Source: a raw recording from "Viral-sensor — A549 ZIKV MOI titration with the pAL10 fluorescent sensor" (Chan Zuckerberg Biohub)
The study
Live A549 human lung adenocarcinoma cells carrying the fluorescent Zika-virus sensor pAL10 were filmed on a Dragonfly confocal, in one uninfected control well and in wells given Zika virus at MOI 0.2, 1 or 5, with 16 fields per condition.

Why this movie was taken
It is one field of the MOI 1 well (05), part of a viral-sensor time-lapse collection; it was not selected for what it shows. Left panel: sensor fluorescence (white). Right panel: label-free phase of the same field, one plane. From general knowledge, not the record, such sensors are anchored in the endoplasmic reticulum and are designed to move into the nucleus when cut by the viral protease. 100 frames, 30 min apart, 0 to 49.5 h after the first frame; time since infection is not recorded. 0.412 µm per pixel. Fluorescence is a projection that may miss part of the cells' depth, shown at fixed contrast with gamma 0.7; bright parts can saturate. Bleaching, drift and focus are uncorrected. Fields of one well may overlap, so they are not independent replicates.

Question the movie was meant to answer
Does the sensor's distribution or brightness, or the cells' appearance, change over time in cells given Zika virus at MOI 1, and if so when and in which cells?

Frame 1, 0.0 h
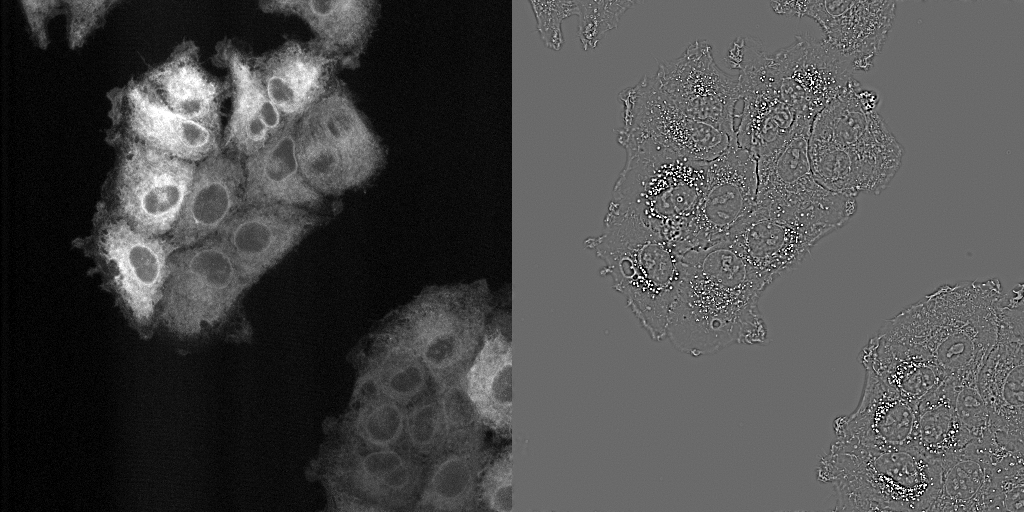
These A549 lung epithelial cells hold the pAL10 sensor on their endoplasmic reticulum (ER), and in this field it still looks uncut. The sensor fills a fine cytoplasmic meshwork and outlines each nucleus with a sharp rim, as expected because the outer nuclear membrane is continuous with the ER, while the nuclear interiors stay darker than the cytoplasm.

In other work, Zika virus translates its polyprotein at the ER and remodels those membranes into replication compartments. Its NS2B-NS3 protease cuts the polyprotein there, and should also cut a sensor of this type, freeing the fluorescent part to enter the nucleus. A nucleus that brightens relative to its cytoplasm would therefore report protease activity cell by cell.

Neighbouring cells differ severalfold in sensor brightness, probably from unequal expression, so overall brightness alone is not evidence of infection. One bright cell has a band of signal across its nucleus, more likely a fold of ER or nuclear envelope, or ER overlying it in the projection, than released sensor.

The cells are flat, spread and joined in islands, with nucleoli visible in phase and refractile granules clustered around many nuclei, possibly lipid droplets or lysosome-related bodies. No cell is rounding or detaching. Cells may already be infected without yet making enough protease to show.

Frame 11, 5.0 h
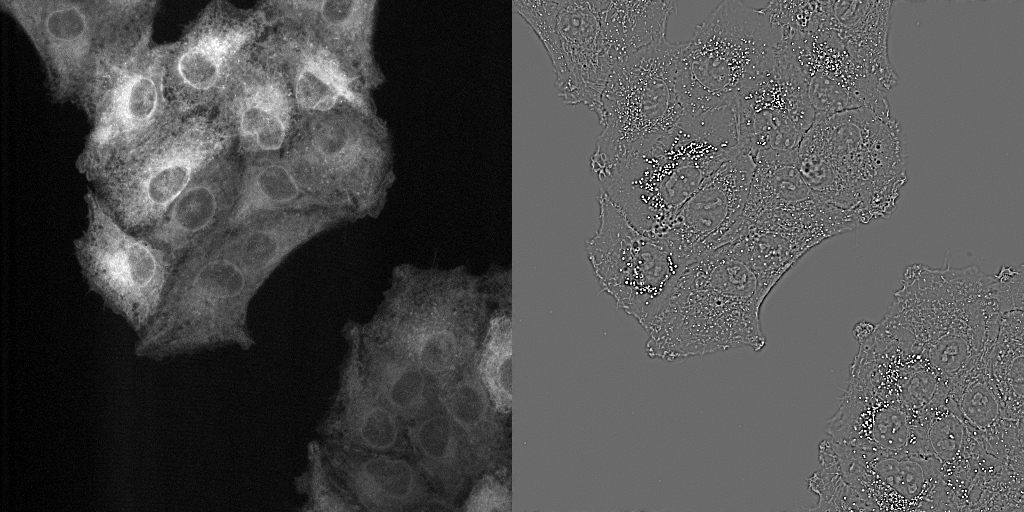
These cells are spreading and joining into a continuous sheet, and none shows convincing sensor release. The cleft between the bright upper cells has closed by 1 h, when one of them extends a broad process toward the neighbouring island. Contact encloses a gap that shrinks but is still open at 5 h, probably narrowed by actin-driven lamellipodia and new cell-cell junctions. As the cells thin, their peripheral ER opens into a more visible meshwork, while the smooth, concave free edge below suggests tension along it.

Many nuclear interiors contrast less with the cytoplasm from 1 h, but the rims persist and the shift appears in many cells at once without building steadily. Flattening, ER above or below the nuclei, or a focus change explains this better than protease cleavage. The band across one bright nucleus disappears, and a similar line crosses another nucleus at 4 h and is gone by 5 h, supporting transient folds or overlying ER.

Granules spread out in some cells but stay clustered in others; this mixed rearrangement does not identify infected cells.

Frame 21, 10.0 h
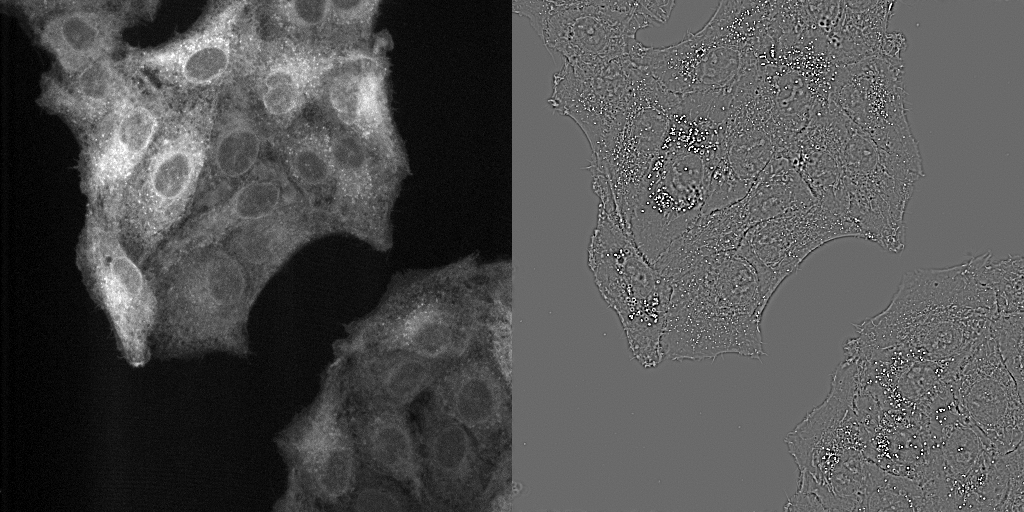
These cells are migrating and rearranging within the sheet, and the sensor still looks largely uncut: most nuclei stay darker than the surrounding ER, with visible rims. One exception is a cell at the field's lower edge, whose nucleus rises from about 0.85 times its cytoplasm at 7.5 h to level with it at 9.5–10 h. That could be the start of release, but a change this small could also come from cell shape or focus. One bright nucleus gains an internal patch at 8.5 h but is darker and mottled by 10 h, so it again looks like folded or overlying ER rather than steady release.

The bright cell at the lower-left margin sends out a tip by 8.5 h and narrows into a spindle by 10 h, probably by losing side adhesions as its neighbours pull and spread. In the upper left, a cell pulls back onto retraction fibres at 7 h and has respread by 8 h, while the enclosed gap beside it stays open. The arched free edge persists while one anchored end advances, and the lower island pushes toward it.

Fine sensor puncta become more obvious from about 7.5–8.5 h in bright and dim cells. They could be compacted ER, sensor in lysosomes, or early virus-remodelled membrane; some were present at 5 h and focus may contribute, so they do not identify infection. In the central bright cell, the granules shift from one side to partly surround the nucleus, probably by microtubule transport.

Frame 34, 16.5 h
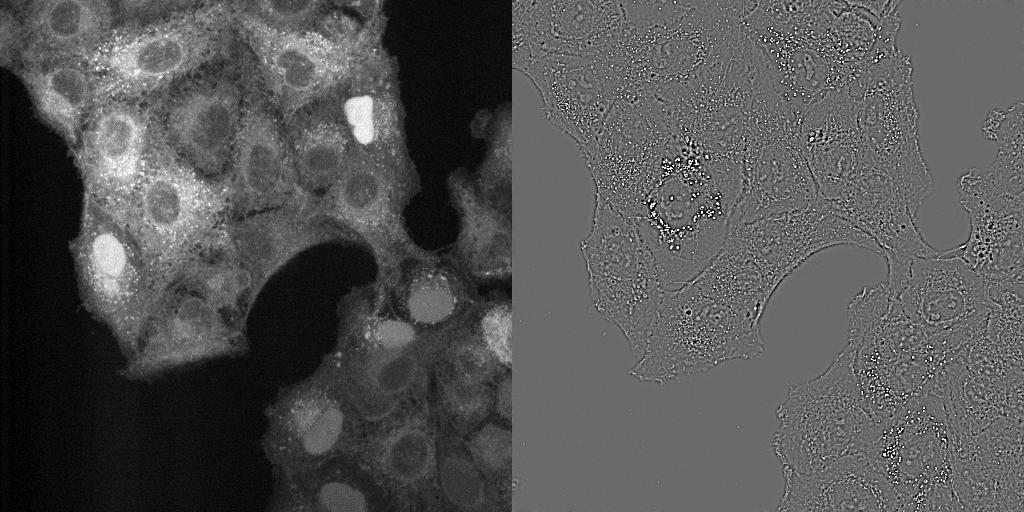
Some infected cells now show the expected sensor release: nuclei fill evenly while their cytoplasmic ER signal fades, as if viral protease is freeing the fluorescent part for nuclear import. The first is a dim cell at the lower edge, whose nucleus is 1.4 times as bright as its thinning cytoplasm at 11 h and 2.1 times by 14 h. In the bright cell at the upper island's right edge, the lobed nucleus evens out at about 12 h, outshines its cytoplasm by 14–14.5 h and looks compact and near saturation by 16.5 h. The spindle cell and a lower-island margin cell follow from 13–14.5 h. In other work, a similar reporter began moving about 8 h after dengue infection [PMC9640912]. Puncta remaining in converted cells may be sensor that the protease cannot reach.

At the top of the lower island, a cell whose nucleus did not yet outshine its cytoplasm divides: chromosomes exclude the ER at 14 h, two bodies part at 14.5 h, and both daughter nuclei are filled by 15 h. Release probably began around mitosis, and import into the rebuilt nuclei then made it visible in both sisters.

Many neighbours keep dark nuclei, so infection or its timing varies between cells. Another dim neighbour rounds up at 14.5 h and gives two daughters by 15.5 h without visible release. The two islands have joined through a bridge first seen at 13 h.

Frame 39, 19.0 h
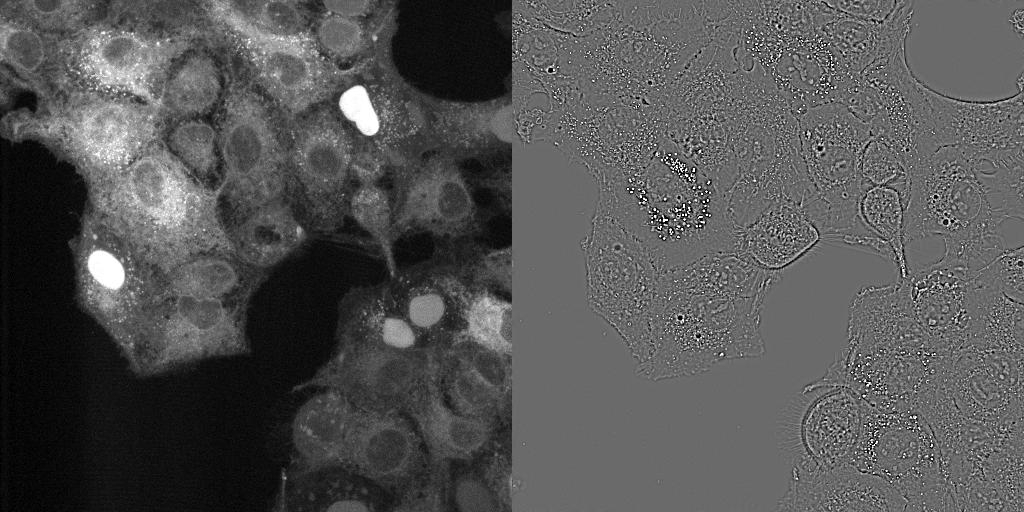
The infected cells are moving further along the release path, while both converted and unconverted cells still enter mitosis. The spindle cell's nucleus becomes compact and near saturation as its cytoplasm dims, so it now matches the lobed nucleus in the upper island. Two converted nuclei at the top of the lower island become smaller, perhaps from cell-shape change or early nuclear stress.

Below them, another converted cell loses its sharply filled nucleus by 18.5 h and is round on retraction fibres by 19 h. Its released sensor has probably spread through the cell as the nuclear envelope broke down, so this loss should not be read as reversed cleavage. A visible daughter pair would confirm it.

Three unconverted cells are also dividing: one upper cell makes two daughters by 18.5 h, the bridge cell does so by 19 h, and the arch cell rounds around a dark patch, probably chromosomes excluding ER. The right-hand neighbour meanwhile spreads and joins the island by 18 h. Most other nuclei stay dark.

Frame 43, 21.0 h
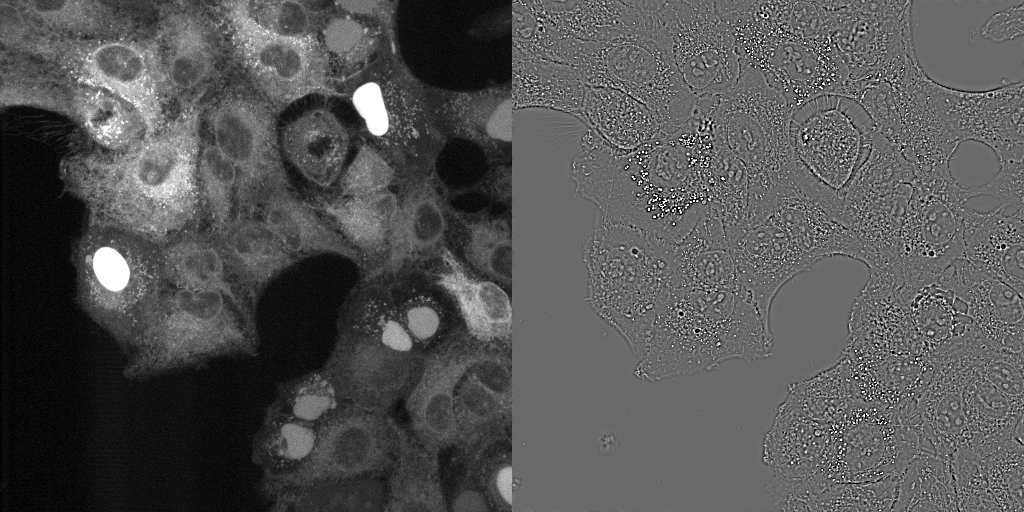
The converted lower-island cell has completed division and returned released sensor to both daughters, supporting the earlier reading that its nuclear signal was lost through envelope breakdown, not reversed cleavage. It is still round at 19.5 h; by 20 h two flattened daughters have filled nuclei, which stand out more by 21 h, probably as import through the rebuilt envelopes continues. Puncta persist beside both nuclei, consistent with sensor that stays outside the nucleus.

The first cell to convert, at the lower edge, seems to be following. Its filled nucleus disappears at 20.5 h as its dark cytoplasm brightens evenly, again the pattern expected when the envelope opens, though the cell is partly out of view and has not yet visibly rounded.

Release is also advancing elsewhere: a nucleus at the upper island's top now evenly outshines its cytoplasm. The spindle cell and lobed nucleus remain near saturation, so further accumulation there cannot be judged.

Unconverted cells keep cycling. The bright upper-left margin cell and the cell beside the lobed nucleus, both spread at 20.5 h, are round on retraction fibres by 21 h, with dark central patches, probably chromosomes excluding ER. The arch cell flattens by 19.5 h, probably after dividing, and the bridge daughters respread, broadening the link between islands.

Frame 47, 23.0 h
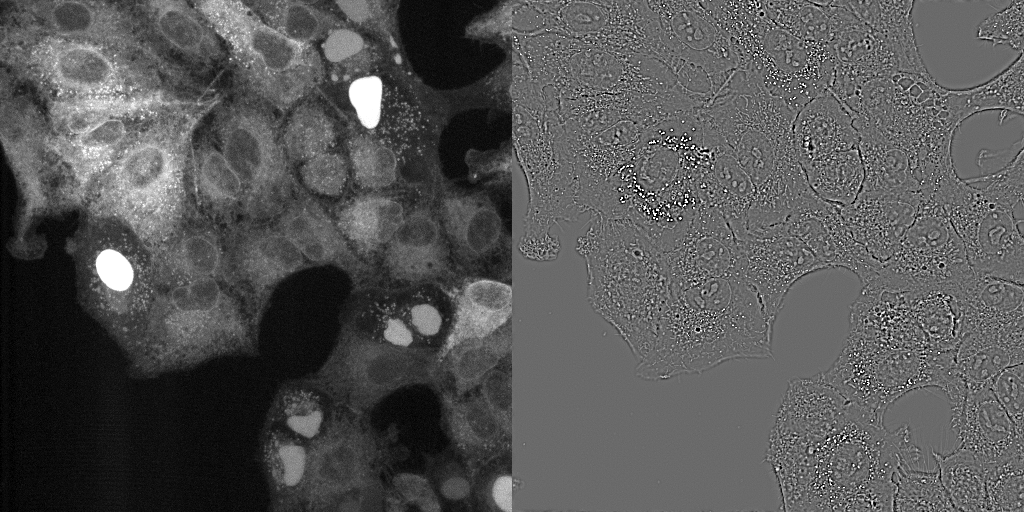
The two unconverted cells that had rounded complete division, supporting the earlier reading of their dark centres as chromosomes. Each forms paired daughters by 21.5 h. The bright upper-left pair flattens by 22.5–23 h, with sharp rims around darker nuclei, so no release is evident after mitosis. The pair beside the lobed nucleus respreads more slowly, and its mottled nuclei do not clearly outshine the cytoplasm.

Converted cells divide too. A second lower-edge cell loses its filled nucleus by 21.5 h, is a round, refractile-rimmed body at 22 h, and shows a filled nucleus in dark cytoplasm again by 23 h; a sister may lie outside the field. The first edge cell remains mostly out of view. The lower-island daughters retain filled nuclei and outside puncta, although the upper daughter's nucleus becomes more angular, perhaps from cytoplasmic crowding or tension. I see no convincing new conversion.

The sheet is also remodelling. From 22 h, an upper-left cell sends a process with a flared tip down the free edge, probably by actin-driven protrusion. In the lower island, a gap widens markedly by 23 h as neighbours draw apart. Contraction or the mitotic rounding beside it could explain this; no cell death is evident there.

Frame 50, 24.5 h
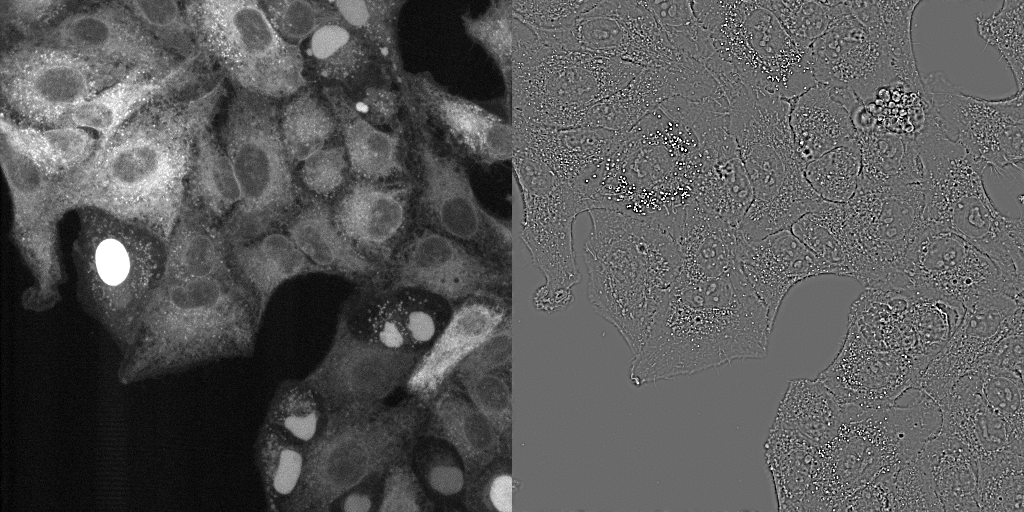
The first clear death in this field is an infected cell with strong sensor release. The converted cell with the lobed nucleus draws its puncta inward by 24 h, then by 24.5 h collapses into a cluster of refractile blebs with only a small bright remnant beside it. A dividing cell would round up smoothly, so this looks like apoptosis, though blebbing alone cannot exclude another death pathway. The saturated nuclear signal vanishes within one frame, so released sensor probably leaked through ruptured membranes, though part of the rounded body may lie outside the projected depth. Death about 10 h after its nucleus outshone the cytoplasm fits viral damage but does not prove it.

The similarly bright spindle cell survives, so strong release does not set a fixed time of death. At the lower edge, the first cell to convert shows a small filled nucleus again at 23.5 h, so it too has probably divided, with its other daughter out of view. Two filled nuclei now stand out against dark cytoplasm there; they are earlier conversions returning after mitosis rather than new release. Neighbours close the lower-island gap, supporting a transient separation, while a bright cell migrates into the right-hand gap.

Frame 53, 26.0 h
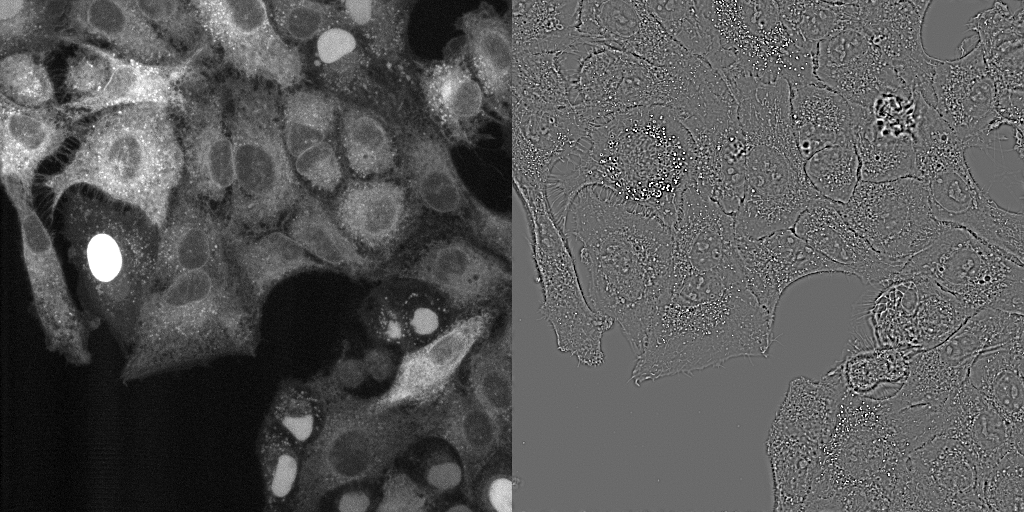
Infected cells with released sensor are deteriorating unevenly while unconverted neighbours still divide. In the converted sister pair at the top of the lower island, born at about 14.5 h, one nucleus shrinks and becomes ragged by 26 h, its puncta merge into brighter clumps, and the cell body turns coarse and wrinkled in phase. This is probably early cytopathic stress, but neither sister has blebbed. The other converted pair, born at 20 h on the island's left margin, keeps compact filled nuclei. The dead cell's bright remnant has faded to fragments by 25 h while its refractile debris persists, supporting leakage. The spindle cell stays saturated and attached.

In an unconverted upper-left cell, chromosomes exclude the ER as a dark patch at 25.5 h, and two daughters have separated by 26 h. The bright central cell and its left neighbours pull apart, leaving fibres across the gap, so contraction strains adhesions without breaking all of them.

Just below the converted pair, a dim spread cell retracts and by 26 h is refractile, with two faint rounded bodies. This could be division or collapse; respreading daughters would favour division.

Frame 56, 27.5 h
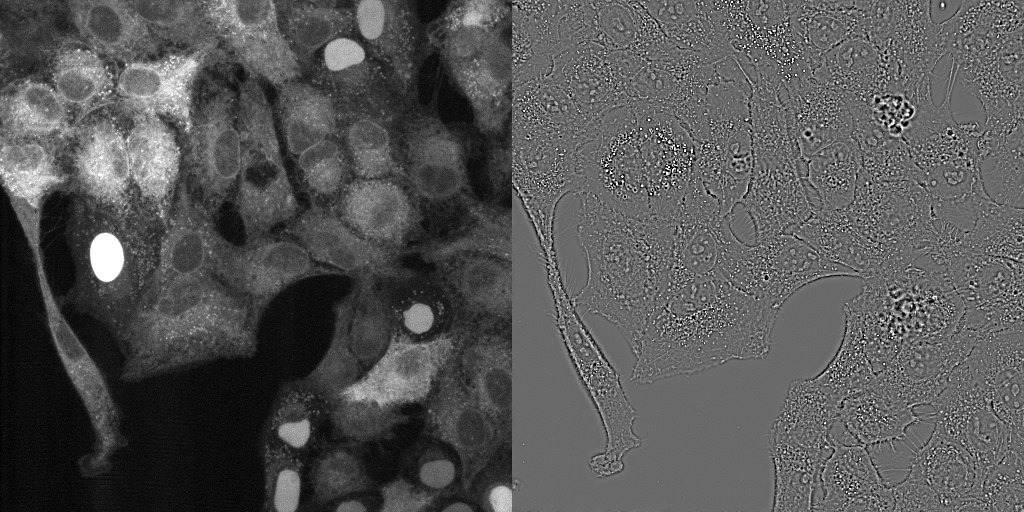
A second infected cell dies: the ragged converted daughter loses its nuclear signal, leaving only a small bright remnant at 26.5 h that is gone by 27 h, while refractile blebs persist in phase. Its death supports the earlier reading of cytopathic stress and probable leakage of released sensor. The sister keeps a filled nucleus, so sharing a mother did not synchronise their deaths.

Unconverted cells keep dividing. The granule-rich central cell splits into two compact daughters by 26.5 h, hung on radial retraction fibres. They respread along these adhesions and largely refill the gap by 27.5 h, sharing the granules and showing no release. Its right-hand neighbour then loses its nuclear rim around a dark chromosome patch. The dim cell below the converted pair flattens into two, favouring division over collapse; another lower-island cell shows a dark patch at 27 h and probable daughters by 27.5 h.

The thin left cell migrates into free space, its nucleus following the front and a tether trailing. The spindle cell, now respread, remains saturated.

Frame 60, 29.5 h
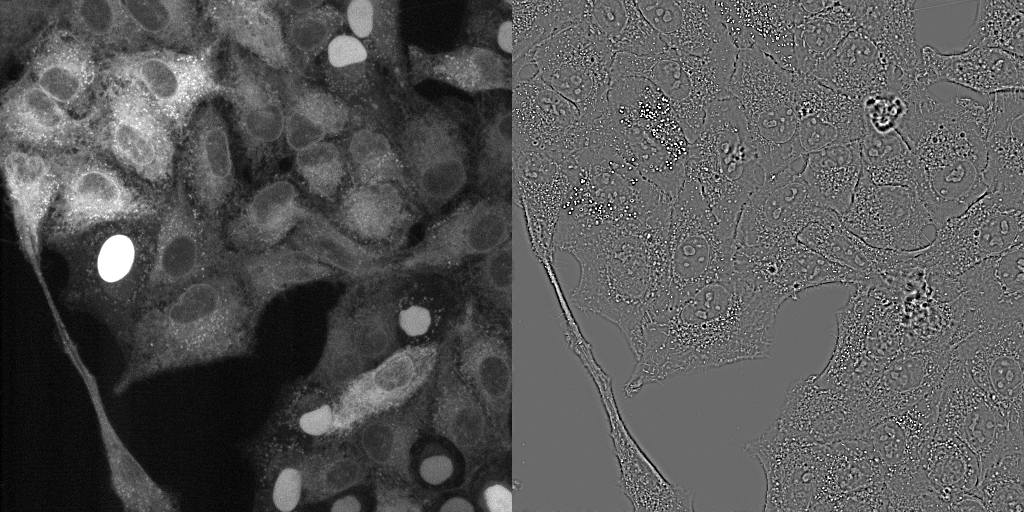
Unconverted cells finish dividing and re-enter the sheet without releasing sensor, while the infected cells hold steady: I see no new conversion or death here. The cell with the dark chromosome patch has split by 28 h, supporting the earlier reading. Its daughters move apart, and by 28.5 h the lower one has spread over the neighbouring gap; both have nuclei darker than the adjoining ER. The granule-rich daughters likewise regain clear nuclear rims by 28–28.5 h as they flatten, and each keeps a share of the granules.

The spindle cell remains saturated and attached, and the surviving converted sister keeps a filled nucleus beside persistent debris. A filled nucleus at the upper-right edge probably moved into view.

The thin left cell migrates farther into open space, its rear drawn into a long tether that still adheres to the bright island, suggesting front protrusion outpaces rear release. At upper right, a gap opens as a cell draws back by 28.5–29 h, then a cell spreads across it by 29.5 h.

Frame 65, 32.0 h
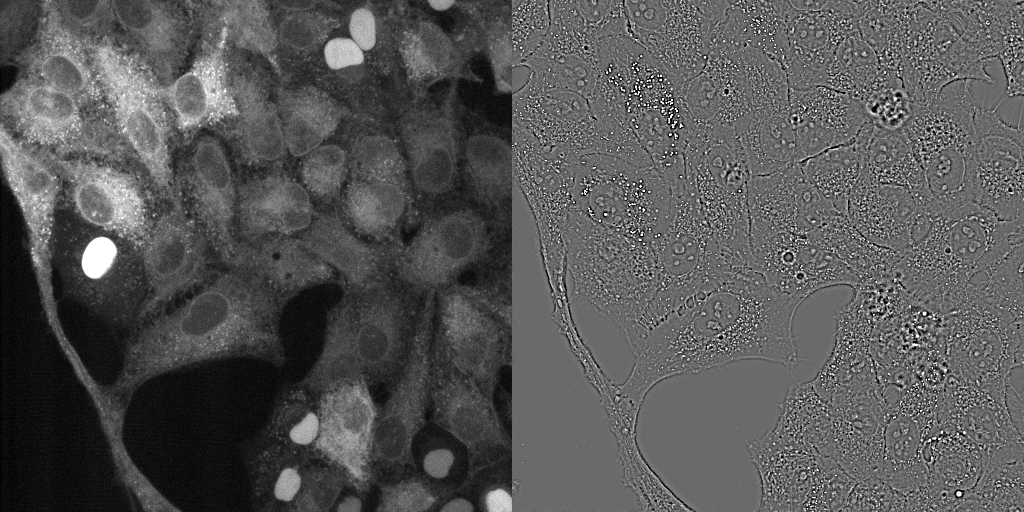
Another infected cell dies: the surviving sister of the pair born at 14.5 h keeps a filled nucleus at 30 h, shrinks to a small bright remnant as refractile blebs appear in phase at 30.5 h, and has lost its signal by 31 h. It outlives its sister by about 4 h, although both came from one division and filled their nuclei together, so virus load or stress tolerance probably varies between cells. The abrupt loss again fits apoptosis-like collapse and leakage of released sensor; the debris persists.

The spindle cell remains attached and saturated; its nucleus is notched only at 31 h, probably a brief indentation. The converted nucleus beside the bright lower-island cell becomes kidney-shaped, perhaps under neighbour pressure. The upper-right converted cell migrates inward, then upward, supporting its arrival from outside. I see no convincing new conversion.

At the free edge, the broad unconverted cell ruffles at its right corner at 30 h, and its left corner joins the long tether by 31 h and widens that contact, enclosing a gap much as early spreading did.

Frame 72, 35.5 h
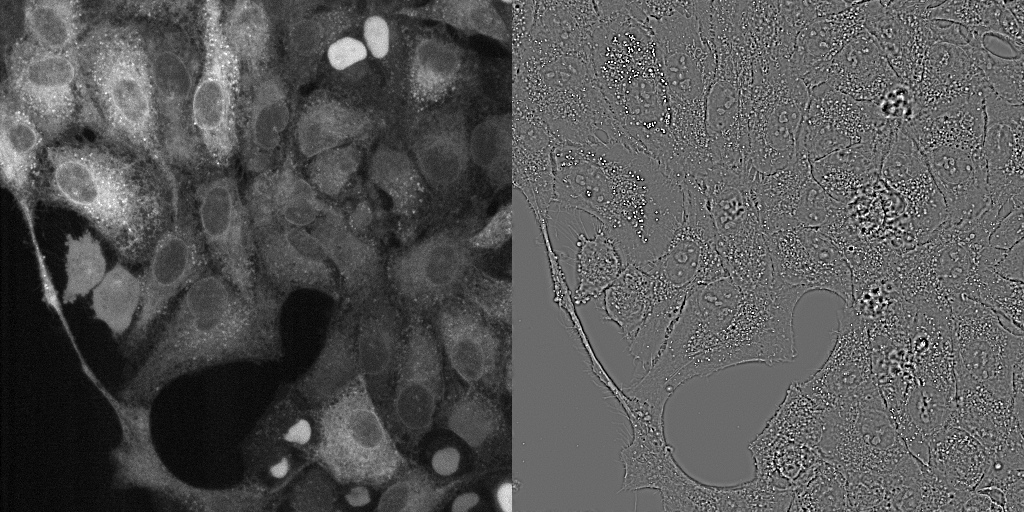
Strong sensor release has not stopped the spindle cell from entering mitosis: this long-saturated infected cell divides. Its nucleus is notched again at 32.5 h, possibly as mitosis begins to deform the envelope, and its cytoplasm brightens evenly by 33 h as released sensor starts leaking out. By 34 h the cell is round with uniform signal, so the envelope has probably broken down. Two bubbling, ruffled bodies at 35 h respread as paired daughters by 35.5 h, favouring division over apoptotic blebbing. Their signal is still diffuse, probably because nuclear import has barely resumed.

In the crowded centre, another nucleus fills by 33 h, becomes lobed and compact at 34–35 h, then loses its signal as refractile blebs appear at 35.5 h. This is probably release followed within about 3 h by death, far faster than in earlier cells, although dying-cell envelope damage could also have let sensor in.

Two converted lower-island nuclei shrink, and the lower cell turns coarse in phase, suggesting growing stress.

